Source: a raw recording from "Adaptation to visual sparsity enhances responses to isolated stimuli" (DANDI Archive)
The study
The authors image genetically targeted neurons in the optic lobe of living, head-fixed flies viewing light and dark patterns, and ask whether and how ON (brightening) and OFF (darkening) pathways adapt to stimulus sparsity, i.e. whether contrast changes are rare and isolated or dense.

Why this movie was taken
It is one of many recordings across cell types and flies, not chosen for what it shows. Mi1 neurons (ON-pathway medulla cells) of a 2-7-day-old female (R19F01_iGluSnFR) express iGluSnFR, brighter when more glutamate reaches the cells. Top: fluorescence. Bottom: difference from each pixel's median in this clip (grey none, white brighter, black dimmer). One optical plane; first minute (0-59.62 s) of a 15 min recording; 5 raw frames averaged per frame, about 0.38 s apart at the stated 13 frames/s (the file also carries a conflicting rate of 3), so fast events are blurred. Background subtracted, smoothed, fixed contrast; bleaching uncorrected, and no motion correction beyond the authors' own. Speckle is photon noise; paired black and white edges may be tissue motion; faint stripes may be stray stimulus light. Stimulus identity and times are not recorded; scale unknown; orientation may be rotated or mirrored.

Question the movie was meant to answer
Does the glutamate signal at Mi1 neurons change during the visual stimulation experiment, and if so where, when and in which direction?

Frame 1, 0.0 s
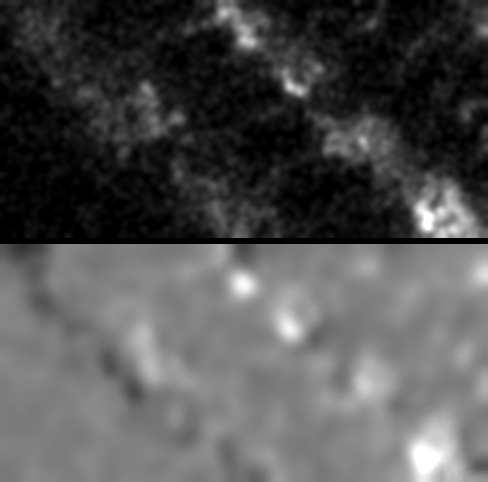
Mi1 neurons repeat once per column across the fly's medulla and carry brightening signals toward the ON motion detector T4. In other work, lamina neuron L1 is a major input to Mi1: photoreceptor histamine hyperpolarises L1 when light increases, so L1 releases less glutamate. On Mi1 dendrites in layers M1 and M5, iGluSnFR falls with light and rises with dark, whereas in the output layers M9/10 it rises weakly to both (PMC6845231). Mi1 turns the drop into an ON response partly through the glutamate-gated chloride channel GluClα; removing it from Mi1 alone does not abolish that response, so parallel inhibition helps (PMC6845231). iGluSnFR reports extracellular glutamate, not Mi1's own voltage.

The plane crosses two roughly parallel bands of Mi1 processes, one strong and broken into clumps, the other fainter. The clumps are probably arbors of neighbouring columns and the bands different medulla layers, though neither can be identified here. All the strong-band clumps start above their medians by 10 to 20%, which could mean more glutamate, early bleaching or a displaced tissue position. The fainter band pairs a bright flank with a dark one, favouring displacement there. A single frame cannot reveal a visual response.

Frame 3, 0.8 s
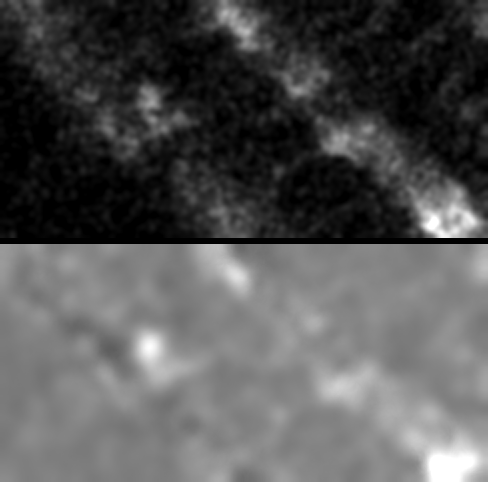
Most Mi1 arbors brighten over this interval, so the iGluSnFR signal rises in both bands, though not everywhere. The third and brightest strong-band clumps climb from about 15% to 22% above median, the compact knob beside the fainter band doubles its excess from about 20 to 40%, and the rest of the fainter band recovers from below its median to near it. The second clump is the exception: it loses its bright focus and eases, but stays more than 10% above median.

More glutamate release in several columns could produce this, because L1 releases glutamate in a graded way within each column. Two other causes compete. The tissue was displaced in the first frame, and the fainter band's dark flank weakens as it settles. Other flies imaged the same way also brighten in the first step, so the start of scanning probably contributes. No stimulus effect can be separated from these yet.

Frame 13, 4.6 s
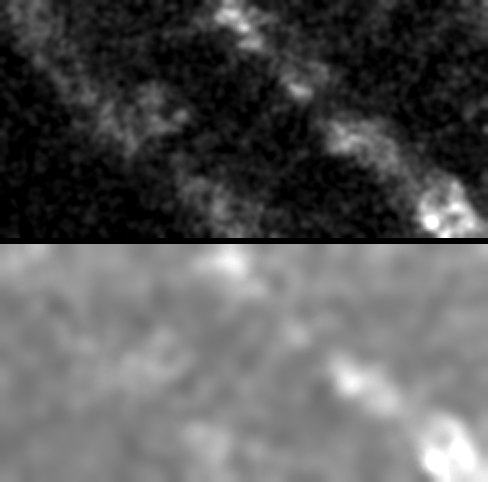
The stimulus light probably reaches the fly from 3.8 s: the background turns grainy between 3.5 and 3.8 s, as added photon noise from stray light would make it. The Mi1 arbors change with it. The strong-band clumps sag from about 20% above median to roughly 5 to 15% by 2.7 to 3.5 s, then at 3.8 s the first two jump to about 30% and by 4.6 s the third and brightest reach nearly as high. The fainter band's knob drops from about 50% to under 10% by 2.7 s and only partly recovers. The rest of that band behaves differently: its upper stretch dips at 3.8 s and rises by 4.6 s, when the grain begins to ease.

The rebound means bleaching alone cannot explain the strong band's elevation. If L1 supplied the glutamate, brightening should lower it, so the fainter band's dip and rise fit L1 better than the strong band's jump does. The jump could reflect another glutamatergic input, incompletely removed stray light or slight depth movement, and one flash cannot decide.

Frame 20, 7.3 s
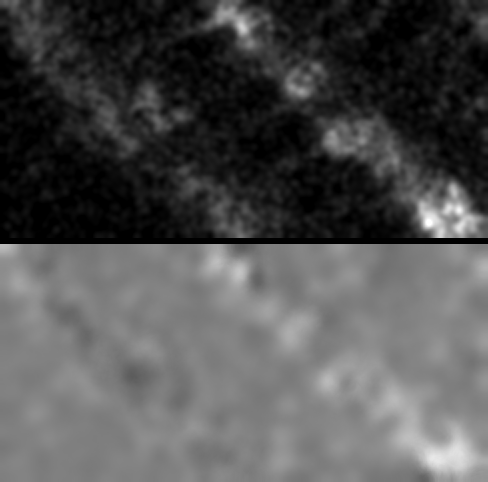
The strong-band Mi1 arbors hold a raised iGluSnFR signal for over two seconds, then ease without returning to their medians. The third and brightest clumps stay about 20 to 30% raised from 4.6 to 5.8 s and near 20% to 6.9 s; the first dips at 5.0 to 5.4 s and recovers. By 7.3 s all are modestly raised.

The background is smooth at 5.0 to 5.4 s, grainy at 5.8 to 6.5 s and smooth again by 6.9 s, so the stimulus light is probably flashing, about once every two seconds. The plateau spans both phases, so neither steady darkness nor stray light explains it; early bleaching could keep the clip's start above median. Parts of the fainter band follow the light better, though weakly. Its upper stretch is below median early in the flash and recovers late, and its knob climbs from about 5% to 20% as darkness returns, then falls below median at 7.3 s. Release from L1 would rise at such a darkening. At 7.3 s the second clump appears as a ring, probably sensor-bearing membrane around unlabelled neurites, and paired edges in the first show that displacement also contributes.

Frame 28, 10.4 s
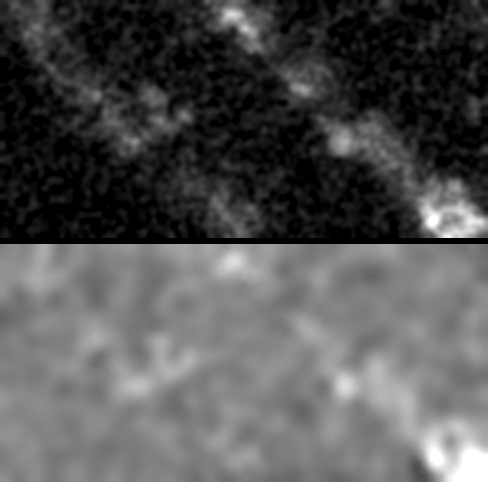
The fainter Mi1 band gives the clearest sign so far of glutamate following the stimulus light. The background is grainy, so probably lit, from 7.7 to 8.5 s and smooth at 8.8 s. Over that last step the fainter band goes from about 5% below median to about 10% above it, in its knob and along its length together, and within another 0.4 s most of the gain has gone. L1 would release more glutamate at exactly such a darkening, and a rise in every part of the band at once is hard to get from a sideways shift.

The strong band takes little part. Its clumps ease at 8.5 s but stay roughly 5 to 13% above median; the third and brightest recover at 8.8 s, while the first does not. When the light returns, the strong band instead rises modestly, most visibly in the second clump at 10.0 s. Movement is present too: the brightest clump gains on one side while its opposite edge darkens at 9.2 and 10.4 s, so its peak cannot be read simply as more glutamate.

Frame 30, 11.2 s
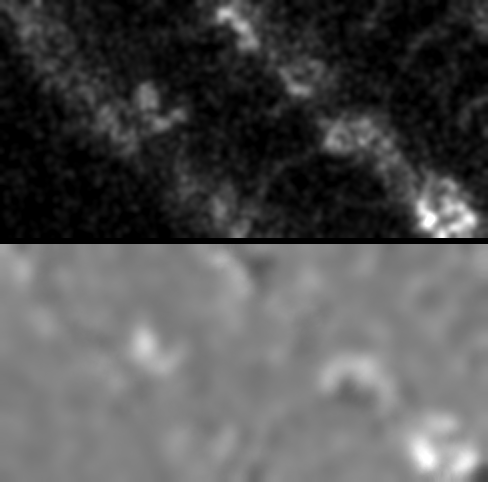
The fainter Mi1 band brightens again as the stimulus light ends, then a clear movement of the medulla takes over. At 10.8 s, as the background grain begins to fall, the upper stretch of the fainter band rises from about 10% to nearly 30% above median and drops back within 0.4 s, as brief release from L1 at darkening would. The second strong-band clump also rises and falls, while the third and brightest decline.

Between 10.8 and 11.2 s the first, third and brightest strong-band clumps and the knob all shift the same way, mainly along the bands, and several pair a raised edge with a lowered one. The third clump becomes a raised arch around a dark core. Glutamate release would brighten arbors in place, so it does not explain a common shift, and the knob's further gain at 11.2 s is probably displacement.

At 11.2 s the clumps resolve into rings and fine strands, and faint thin processes, probably Mi1 neurites, appear in the gaps. Lower photon noise in the dark phase sharpens them, perhaps with stiller tissue or a different depth.

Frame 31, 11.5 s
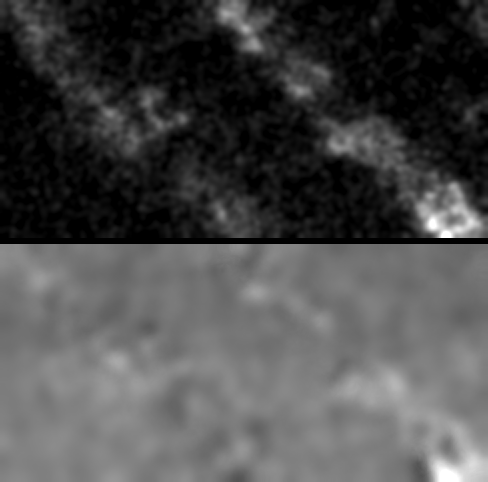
The medulla appears to swing back in the opposite direction, so the Mi1 arbors again report tissue movement more than glutamate. The edges reverse within one 0.4 s step: the lowered flank of the first strong-band clump gives way to a raised spot, and the brightest clump, previously lowered at its outer corner, is now strongly raised there and lowered on its inner side. A reversal shared by separate columns is easier to explain by the brain rebounding, perhaps from muscle or gut movement, than by each column's glutamate release switching sides.

Depth probably changes too. The knob beside the fainter band loses its compact body and its raised signal, while the third clump's rings and the faint neurites soften. The third clump fills in from an arch to a modestly raised patch. Extra glutamate could contribute there, but its dark core was probably made by displacement, so its filling is not evidence of new release.

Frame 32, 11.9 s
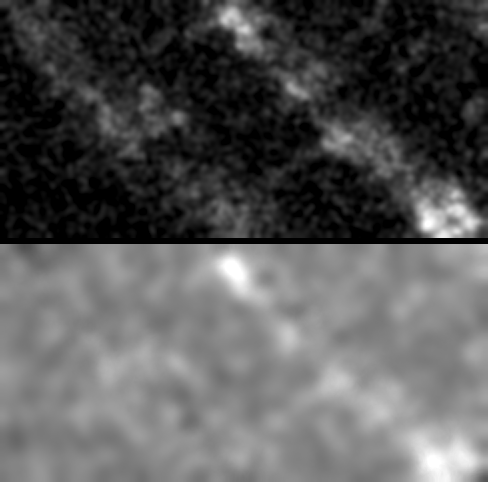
The strong-band Mi1 arbors brighten partly together as the stimulus light probably returns: the background turns grainy between 11.5 and 11.9 s. The first clump goes from near its median to about 25% above it, the second from below median to about 12%, and the third and brightest to about 20%. The fainter band is mixed, its knob rising but its upper stretch staying slightly below median.

This rise has the wrong sign for L1, which should release less glutamate when light comes on. Another glutamatergic neighbour could release more; in other work the output layers of Mi1 show weak glutamate rises to both light and dark (PMC6845231). Stray light adds a faint uniform haze but would not favour the first clump so strongly. Movement still contributes: the second clump's gain is confined to the flank facing the fainter band, a small lowered spot sits beside the first clump, and rings in the brightest one blur, though photon noise also blurs them. One averaged frame cannot establish a response.

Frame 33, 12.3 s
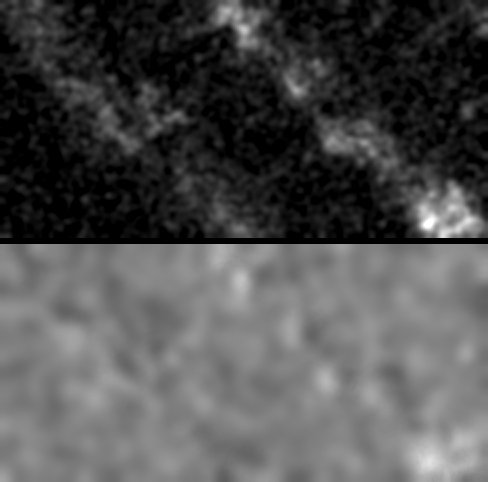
The Mi1 arbors lose most of the rise they had just gained, so any increase in glutamate was brief. Within about 0.4 s the first clump falls from about 25% to under 10% above median, the second and third come close to their medians, and the brightest eases to about 10%. Most of the fainter band falls too, its knob to slightly below median. The background is still grainy, so the light is probably still on. A fall in both bands during light would fit less release from L1. Clearance of a short glutamate pulse could also be this fast, since iGluSnFR signals elsewhere decay over about 20 to 100 ms or somewhat longer (PMC7255799).

A small tissue shift is also present. The first three clumps keep raised spots on the side facing the fainter band and have lowered patches on the opposite side, a shared polarity that column-by-column release would not readily produce. The strong-band rise at 11.9 s therefore lasted one averaged frame and was bracketed by movement, which keeps it a weak glutamate candidate.

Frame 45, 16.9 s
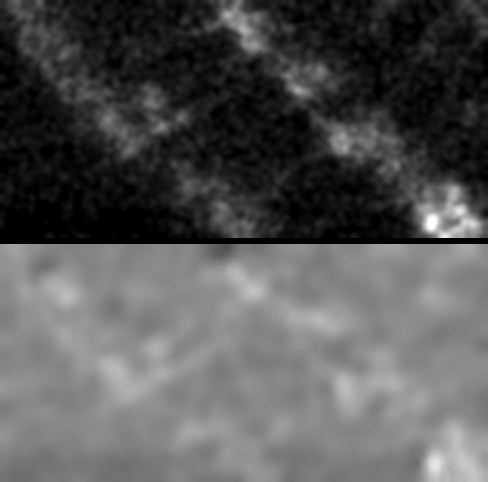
The fainter Mi1 band continues to brighten as the stimulus light goes off, so its iGluSnFR signal is following the flicker. Judged by background grain, the light is on at 13.8 to 14.6 s and again at 15.8 to 16.5 s. The band's upper stretch rises at 13.1 s; the band as a whole rises from its median to about 12% above it at 15.0 s, and from just below median to about 15% above it at 16.9 s, each rise coming as the grain falls. More glutamate from L1 at each darkening is the simplest account, and repetition makes a chance movement less likely.

The strong band responds less regularly. Its first clump is raised during light at 14.2 to 14.6 s, but at 16.9 s the second clump gains most and the first does not change. Part of the apparent rise at 16.9 s is a small background offset, though the fainter band stays clearly raised after allowing for it. A thin process running from the knob, probably a neurite, brightens too, and lowered spots lie at the trailing ends of the first clump and fainter band, so displacement adds to the rise.

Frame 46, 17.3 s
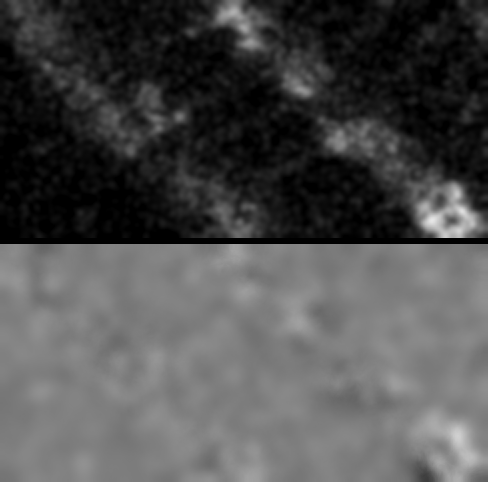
The Mi1 arbors lose the rise within about 0.4 s, so the fainter band's response at 16.9 s was transient. The band falls from about 15% above median to near it, with its knob and the thin process running from the knob, although the background stays smooth and the light has probably not returned. The rises at 8.8, 10.8 and 15.0 s also faded within about one averaged frame, so a short pulse of glutamate at darkening, then clearance, fits well. The first three strong-band clumps keep only patchy excess.

Tissue movement contributes. The end of the first clump that was lowered is now slightly raised, as if the medulla had swung back. The second clump pairs a raised flank facing the fainter band with a lowered opposite flank, and the third is lowered along one edge. The brightest clump stays raised across part of its body but darkens at its inner corner, and its membrane resolves into rings around dark cores. The edge reversal therefore limits how exactly the size of the 16.9 s rise can be read, but not its timing relative to the earlier ones.

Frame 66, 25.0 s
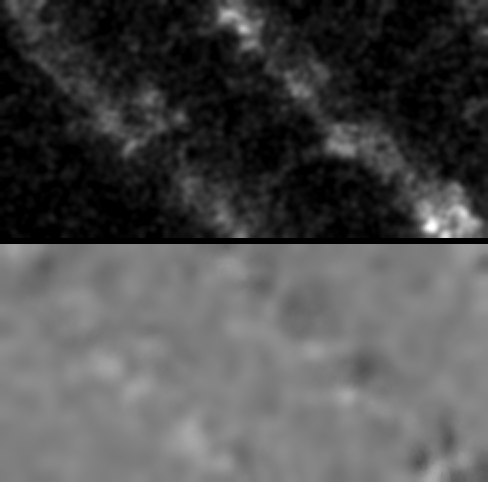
The Mi1 arbors of both bands pass through a shared low in iGluSnFR signal, then partly recover. The background stays smooth throughout, so the flashing has probably stopped. The strong band falls from a few percent above median to about 3 to 7% below it between 18.5 and 22 s, and the fainter band falls to about 10% below. By 23.8 s most arbors are back near their medians. Some other flies in the same dataset show a smaller low at this point, so it may follow the end of the flicker. It is not the fall that L1 should produce at light onset; a slower change in glutamate after repeated flashes is possible, and a small change in depth could add to it.

All four strong-band clumps, not only the brightest, have now lost the excess of 10 to 20% with which the clip began. Bleaching or a lasting shift may contribute, though much of the fainter band had less early excess to lose.

At 25.0 s the second clump is lowered while patches of the fainter band are raised. A raised spot lies just beyond the second clump and the third pairs lowered and raised edges, so displacement remains likely there.

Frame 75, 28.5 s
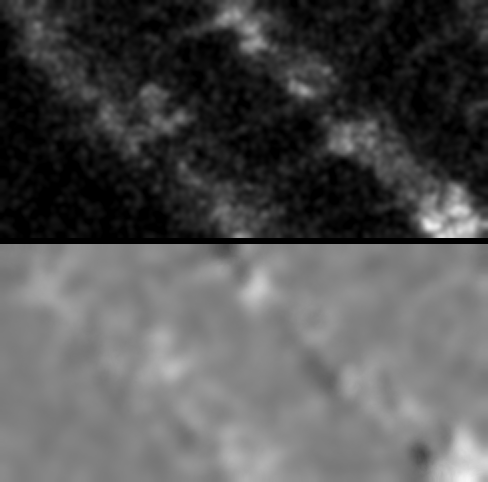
The Mi1 arbors end this interval with a brief rise shared by both bands. At 28.5 s every arbor lies above its median, the strong-band clumps by 4 to 9% and the fainter band by about 13%, most in its knob. Earlier the knob and neighbouring fainter-band stretch had already been modestly raised, on and off, between 25.4 and 26.9 s, while the strong band stayed near median. The background becomes slightly grainier at 28.5 s, and it does so at about this time in other flies shown the experiment, so a stimulus event is a plausible trigger. A rise in every arbor favours more glutamate, but its direction does not show whether light increased or decreased locally.

Movement also occurs. The medulla swings along the bands and back between 25.0 and 25.8 s, which explains the paired edges at 25.4 s. By 28.5 s it is displaced toward the brightest end: the first, third and brightest clumps carry raised patches on that side and lowered spots on the other. The brightest clump's new excess shows that bleaching alone did not cause its earlier loss.

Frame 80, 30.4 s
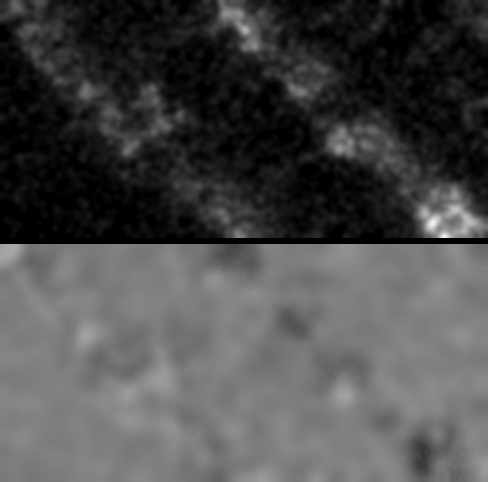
The Mi1 arbors lose the rise seen at 28.5 s over about 0.8 s, so it was not sustained glutamate release. At 28.8 s the first two strong-band clumps and the fainter band still carry some excess, but by 29.2 to 29.6 s most arbors lie near their medians. The brightest clump loses its broad excess within the first 0.4 s, and lowered patches then recur on its inner side. Clearance of glutamate could account for the shared fall, while the brightest clump's abrupt loss with edge contrast favours movement there.

By 30.4 s the medulla is displaced mainly along the bands, toward the brightest end, rather than toward the fainter band. The first and third clumps pair lowered and raised edges, and the knob region pairs a lowered core with a raised far edge. The first two clumps are nonetheless about 10% low as a whole, whereas the fainter band is near its median. Less glutamate, which would fit brightening if L1 is the source, could add to this, but a change in depth could too.

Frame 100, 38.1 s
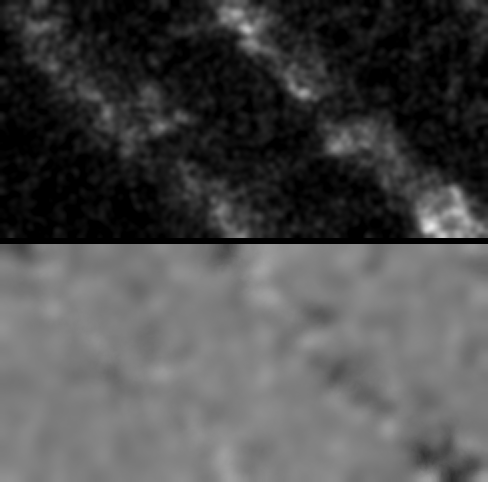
The Mi1 arbors of both bands share a shallow low in iGluSnFR signal that then fades first in the fainter band. From about 31.9 to 35.0 s the strong band lies about 4 to 9% below median and the fainter band about 4 to 9% below. By 36 to 38 s the fainter band and the first clump are close to median again, while the third and brightest clumps stay low. The brightest clump's deficit is conspicuous because it is the brightest structure; in proportion it matches that of its neighbours.

A dip shared by separate columns and layers is harder to explain by a sideways shift than by less glutamate or a change in depth; reduced release from L1 would fit relative brightening. The background shows no matching rise in stray light, so nothing ties the dip to a flash. Some displacement is present as well: lowered patches in the brightest clump move from its inner side to its outer corner, and at 38.1 s the first clump is raised and the second lowered on the side away from the fainter band. No clear visual response emerges.

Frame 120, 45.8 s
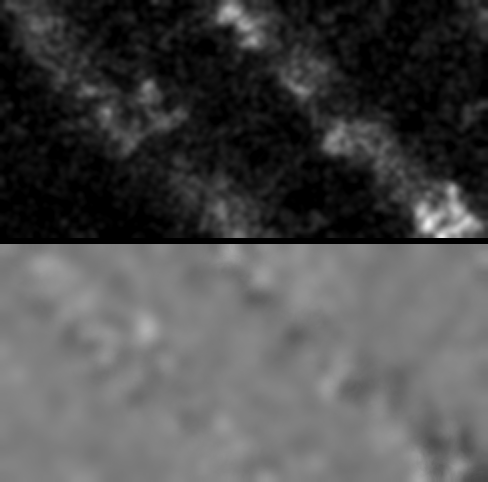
The Mi1 arbors show no lasting glutamate change shared across columns. The strong band stays a few percent below its median and the fainter band within a few percent of it. The first three strong-band clumps are very slightly raised at 40.8 s, but near or below their medians by 41.9 s. By 43.1 s the second, third and brightest clumps carry focal dips, which partly soften by 44.6 s. Release rising and then falling could do this, but the first clump pairs raised and lowered edges at both 40.8 and 43.1 s, so movement probably contributes.

The brightest clump keeps a partial deficit throughout, deepest at 41.5 and 43.1 s, although its inner flank is raised at 40.8 s and again at 45.8 s. A lasting shift in position or depth fits this patchwork better than bleaching or reduced release alone.

At 45.8 s the knob and parts of the fainter band rise slightly while the strong band stays mixed. Layer-specific glutamate release is possible, but the knob's branches and the brightest clump's strands are also sharper, suggesting a stiller moment or different depth.

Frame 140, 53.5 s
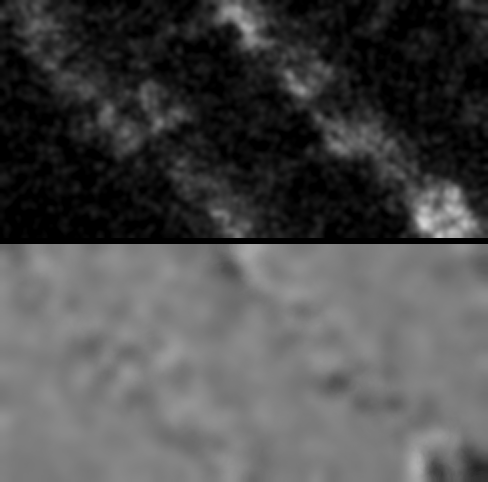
The Mi1 arbors of both bands share a rise in iGluSnFR signal lasting about two seconds, the main event of this interval. It begins at 46.9 s; by 48.1 s the strong band is about 5% and the fainter band about 12% above median, and both are fading by 48.8 to 49.2 s. The background is slightly grainier over the same two seconds, as it is at about this time in other flies, so the rise is probably linked to a stimulus event. More glutamate across columns would produce such a rise, but if the light increased, L1 alone should have done the opposite, so the source is uncertain; a shared depth change also remains possible.

Both bands then sink to about 5 to 8% below median at 50.4 s, and the strong band stays there to 53.5 s. The third clump dips most, up to about 14%, which could mean less glutamate in that column or a small depth shift. By 53.5 s the brightest clump has a raised inner rim around a lowered core and the first clump is raised on the side away from the fainter band, opposite polarities that suggest rotation or deformation of the tissue.

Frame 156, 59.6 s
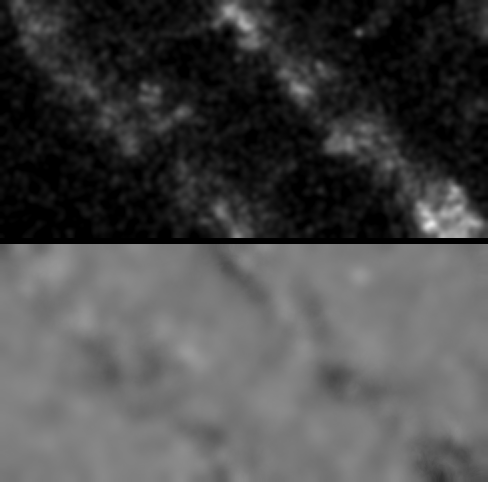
The Mi1 arbors rise together once more and then fall. At 55.0 to 55.8 s most of both bands lie above their medians, the fainter band by about 5% and its knob by more than 10%; by 59.6 s both bands lie several percent below. The background again becomes slightly grainier at 55.0 s. Like the rises at 28.5 and 46.9 to 48.8 s, this one coincides with a change in background that other flies share at roughly the same time, which makes a stimulus-linked rise likely. Whether glutamate or a stimulus-evoked movement produces it is not settled.

The third clump's deficit reverses to a rise at 56.5 s, then returns from 57.7 s. At 59.6 s the first clump is lowered on the flank facing the fainter band and the second on the opposite flank, which favours deformation or a depth change.

Over the minute all four strong-band clumps fall by roughly 20 to 30% of their median signal, mostly before 20 s, while most of the fainter band falls less. Uniform bleaching would not spare one band, so slow drift or falling glutamate in the strong band's layer may contribute; adaptation cannot be tested.

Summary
Mi1 neurons carry brightening signals in each medulla column. In other work, L1 releases less glutamate when light increases and more when it decreases; Mi1 inverts this partly through GluClα, with parallel inhibition (PMC6845231). iGluSnFR on Mi1 membrane reports this glutamate, not Mi1 voltage.

Here two bands of Mi1 arbors, probably different layers, persist throughout. From 3.8 to about 16.5 s the background turns grainy about every 2 s, then stays smooth; four other Mi1 flies show the same pattern, so stray light from flashes probably marks the stimulus. During it the fainter band brightens as the light goes off, most clearly at 8.8, 10.8, 15.0 and 16.9 s, by about 6% on average, each time for about one averaged frame. The strong band instead tends to rise slightly as light comes on (3.8, 10.0, 11.9 s). When the flashes stop, both bands sink, lowest at 18.5-22 s, and recover by 24 s. Later they rise together at 28.5, 46.9-48.8 and 55.0-55.8 s, with a shallow shared low at 31.9-35 s. Movement recurs throughout, with sharp swings at 11.2-11.5 and 25.4-25.8 s. All strong-band clumps lose roughly 20-30% of their median signal over the minute, mostly before 20 s.

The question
Yes, probably. The best evidence is in the fainter band between 3.8 and 17 s: glutamate signal rises briefly at light-off, the direction expected of L1. It repeats with the flicker while fitted tissue shifts do not, and the equivalent band in four other flies shows the same sign, falling in light and rising by about 8-22% at light-off. In this fly the response is weaker and a sustained fall in light is not resolved. The strong band's small rise at light-on (about 4%) is not seen in those flies, so it is uncertain. The shared rises at 28.5, 46.9-48.8 and 55.0-55.8 s coincide with background changes common to other flies, so they are probably stimulus-linked, but their cause is open. Light timing is inferred from noise, fast events are blurred, and the patterns are unknown, so adaptation to sparsity cannot be tested.

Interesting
1. The two bands differ in how they follow the flashes. The fainter may lie in a dendritic layer receiving L1 input and the strong one in an output layer, where weak glutamate rises to both light and dark have been reported (PMC6845231). I am fairly confident of the difference, moderately of the layers. Tracing the arbors in depth and recording the stimulus clock would test it.

2. The fainter band's light-off rise is smaller here than in most of the other flies. Its columns may view a less stimulated part of the screen, or movement may dilute it. Confidence in either is low. Mapping receptive fields column by column would show which.

3. The strong band's early excess fades in all its clumps, while most of the fainter band changes less. Bleaching alone should affect both, so drift in depth or falling glutamate may add to it; confidence in a biological cause is low. A glutamate-insensitive marker in the same arbors, imaged in volume and in darkness, would separate these.

